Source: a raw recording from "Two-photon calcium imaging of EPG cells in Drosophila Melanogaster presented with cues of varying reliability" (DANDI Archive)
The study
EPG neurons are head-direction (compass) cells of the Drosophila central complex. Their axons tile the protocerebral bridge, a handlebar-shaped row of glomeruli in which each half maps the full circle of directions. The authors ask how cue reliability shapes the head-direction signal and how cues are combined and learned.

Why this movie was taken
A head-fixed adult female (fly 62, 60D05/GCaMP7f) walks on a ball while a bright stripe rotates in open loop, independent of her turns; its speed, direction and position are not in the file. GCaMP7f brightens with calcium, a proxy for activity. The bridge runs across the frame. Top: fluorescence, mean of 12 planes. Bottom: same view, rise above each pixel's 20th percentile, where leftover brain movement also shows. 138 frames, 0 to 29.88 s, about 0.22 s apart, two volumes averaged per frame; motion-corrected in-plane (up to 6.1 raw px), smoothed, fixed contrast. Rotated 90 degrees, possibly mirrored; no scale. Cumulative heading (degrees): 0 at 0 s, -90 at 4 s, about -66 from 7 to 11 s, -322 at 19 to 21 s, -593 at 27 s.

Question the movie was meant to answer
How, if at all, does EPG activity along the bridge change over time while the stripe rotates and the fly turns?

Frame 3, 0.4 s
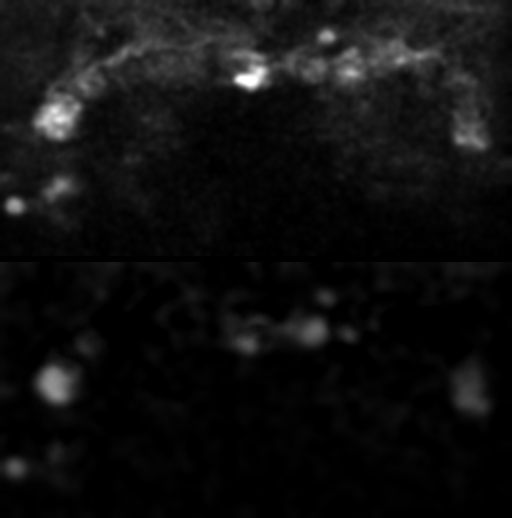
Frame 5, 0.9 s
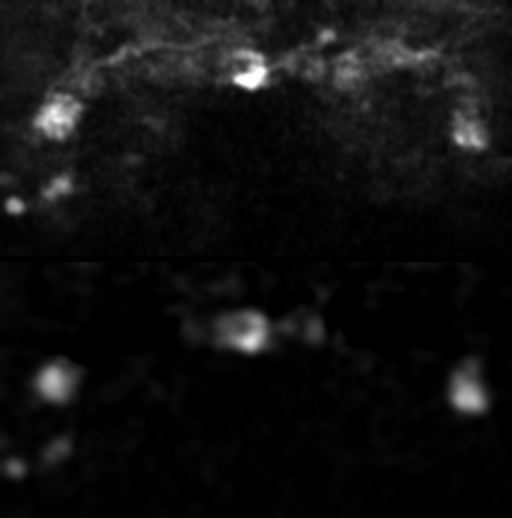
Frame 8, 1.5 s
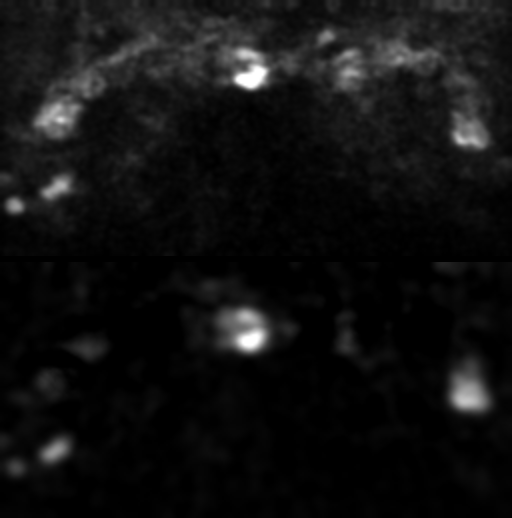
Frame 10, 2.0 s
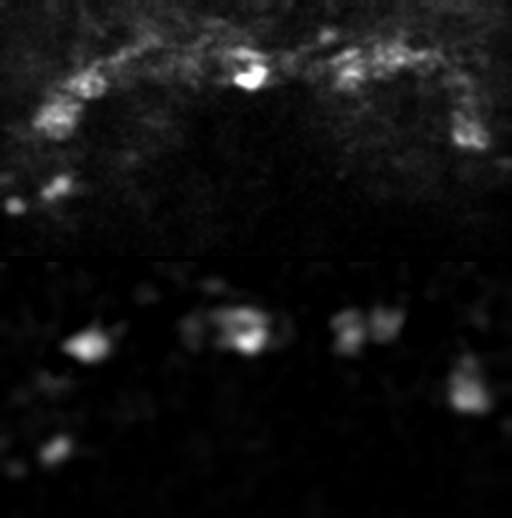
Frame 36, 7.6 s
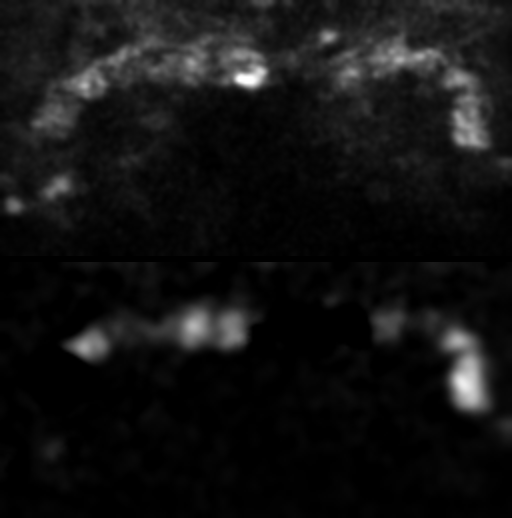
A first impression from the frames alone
The seam pulses keep phase like an external clock, at fixed glomeruli, through about 590 degrees of turning. Seen: both glomeruli light together at about 0.4, 2.4, 4.4, 6.5, 8.3, 10.4, 12.4, 14.2, 16.1, 18.1, 20.1, 22.0, 24.0, 26.0, 27.9 and 29.8 s. A constant 1.96 s grid fitted from the first to the last pulse misses these noted times by at most about 0.24 s, roughly one frame, and the error does not accumulate. The grid holds while heading is fixed and while the fly turns about 200 and 270 degrees. Inference: an internal oscillator or drifting bump would be expected to wander in phase, so a constant-speed stripe is the simplest clock. The pulse also stays in the same glomeruli, so at this position the link between vision and compass was apparently not remapped within 30 s despite conflict with self-motion.

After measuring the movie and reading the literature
Fly compass pulses keep time with unlogged stripe
In one fly, one spot in the compass lit up about every 1.95 seconds, 15 of 15 times, whether or not the fly turned, most likely paced by a circling stripe whose position was not recorded, but the rest of the compass did not circle steadily with it, so a fixed stripe-to-compass map is not shown.

Two tests that the claim needs could not be run: alignment to the stripe's logged position, and darkness. What follows is therefore about timing; the stripe as cause is inferred.

The seam glomeruli of this fly do beat. Outer-left and inner-right glomeruli, which represent nearby directions in the map's two copies, brighten together every 1.95 s, in 15 of 15 interior cycles, one of them weakly. The trace peaks at 0.512 Hz with R2 0.66, and none of 2,000 red-noise surrogates matches it. Neighbours are in antiphase, the pattern is mirrored across the bridge, and background is flat. Plane and volume averaging or motion would not produce that. The beat continues while the fly is still and while it turns, and does not follow heading one-to-one.

An external clock is likely. Methods list stripes at 90 and 180 deg/s among seven speeds. Here the rate is 184.4 deg/s; flies 64 and 68 beat at 94.3 and fly 65 weakly at 189. So 4 of 5 open-loop recordings, this one included, show a rhythm 2-5% above a listed speed. The fifth, from the same fly, shows none, nor does one closed-loop movie. That silence argues against an always-on oscillator, but also shows that a rotating stripe does not always impose a beat.

The first reader's further claim, constant phase and an unchanged map, is weaker. Phase drift was judged against a clock fitted to the same pulses. Heading falls almost steadily with time (r = -0.93), so a 2.00 s stripe with a slip of 0.225 +- 0.026 cycle per turn fits nearly as well as a drift-free 1.9525 s one (residual SD 0.075 and 0.069 s). If the true rate were fly 65's 189 deg/s, this fly slipped by about 0.3 cycle. Jitter alone does not reject a drifting oscillator (p 0.10-0.23).

A pulse at the seam is also not a fixed map. Decoded over the whole bridge, activity centres on the seam at 11 of 15 pulses, and the four misses are consecutive. Half a cycle later its position is scattered and covaries with heading. From 20.3 to 26.9 s the bump stays within about a third of a circle, although a following bump would circle about three times.

The simplest account is a fast stripe that tugs the compass each revolution without fully capturing it; self-motion or inertia as the counterweight is untested. The nearest paper I opened tracks cue-locked EPG responses to a bar at about 18 deg/s. The source paper's Extended Data Fig. 7 uses this stimulus but could not be seen. What is left as new is partial capture near 180 deg/s, in one recording of one fly: sound, mostly expected, of modest interest.

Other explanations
1. Stripe-paced, but with slow slip (linked to heading or to time) at a true 2.00 or 1.91 s period. Not separable from a fixed map; about 50% as a refinement of the main account. For: fits in a check and the 2% rate mismatch. Against: no-slip 1.9525 s fits slightly better.
2. Internal oscillator, about 4%. For: jitter tests do not exclude it. Against: absent in the same fly's other recording; other flies' rates lie near listed stripe speeds.
3. Heading or periodic turning drives it, about 4%. For: 1 s heading sampling cannot resolve a 1.95 s turning rhythm. Against: pulses at 6.5-10.4 s with logged heading fixed at -66 deg; slope far from 1.
4. Processing artefact, about 2%. Averaging 12 planes cannot create a beat in antiphase between neighbours and mirrored across halves, though it can mix glomeruli or cell bodies, as at the bright midline blob. Averaging two volumes (0.22 s) gives about 9 samples per beat; aliasing would need activity near 4 Hz, beyond any listed stripe speed. The bottom panel's baseline subtraction was avoided by using the top panel. Motion: up to 6.1 px here, but 6.3 px in the same fly's movie without a beat. The 30 s excerpt is what makes time and heading collinear.

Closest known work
- PMC9729112 (opened, passages), nearest: EPG neurons respond to an open-loop rotating bar, and preferred cue position is measured cycle by cycle. Same kind of cue-locked measure; bar about ten times slower (18 deg/s). Left as new: only a beat near 180 deg/s with partial following, in 1 recording.
- PMC12321575 (opened, passages): bump follows the cue against self-motion in some flies; open-loop stripe at the same speeds in Methods. Differs: no account found of pulse phase at 180 deg/s.
- PMC5440168 (opened): passages found concern angular-velocity tuning.
- PMC12724720 (opened): passage found covers closed loop and darkness.
- PMC7753972, PMC8115876, PMC4704792: tried, not available, so not read; from memory they concern visual remapping and cue control of the bump.

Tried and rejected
- Unwrapped whole-bridge phase as a frequency measure: slips when the population vector is short.
- Winding number for following: right in closed loop (4.06 turns for about 4.0 of heading), but gives about 4 turns for fly 68 whose rhythm implies about 7.8; used only for 20.3-26.9 s, where the vector is mostly strong (median length 0.67, minimum 0.31).
- Travelling-wave index: weak and sign-changing in this movie.
- Residual and lag-1 tests against an accumulating-jitter oscillator: inconclusive.
- My first reading that fly 65 has no rhythm: replaced by a weak one at 189 deg/s after a red-noise test.
- Peak-time regression in fly 68: uninformative.

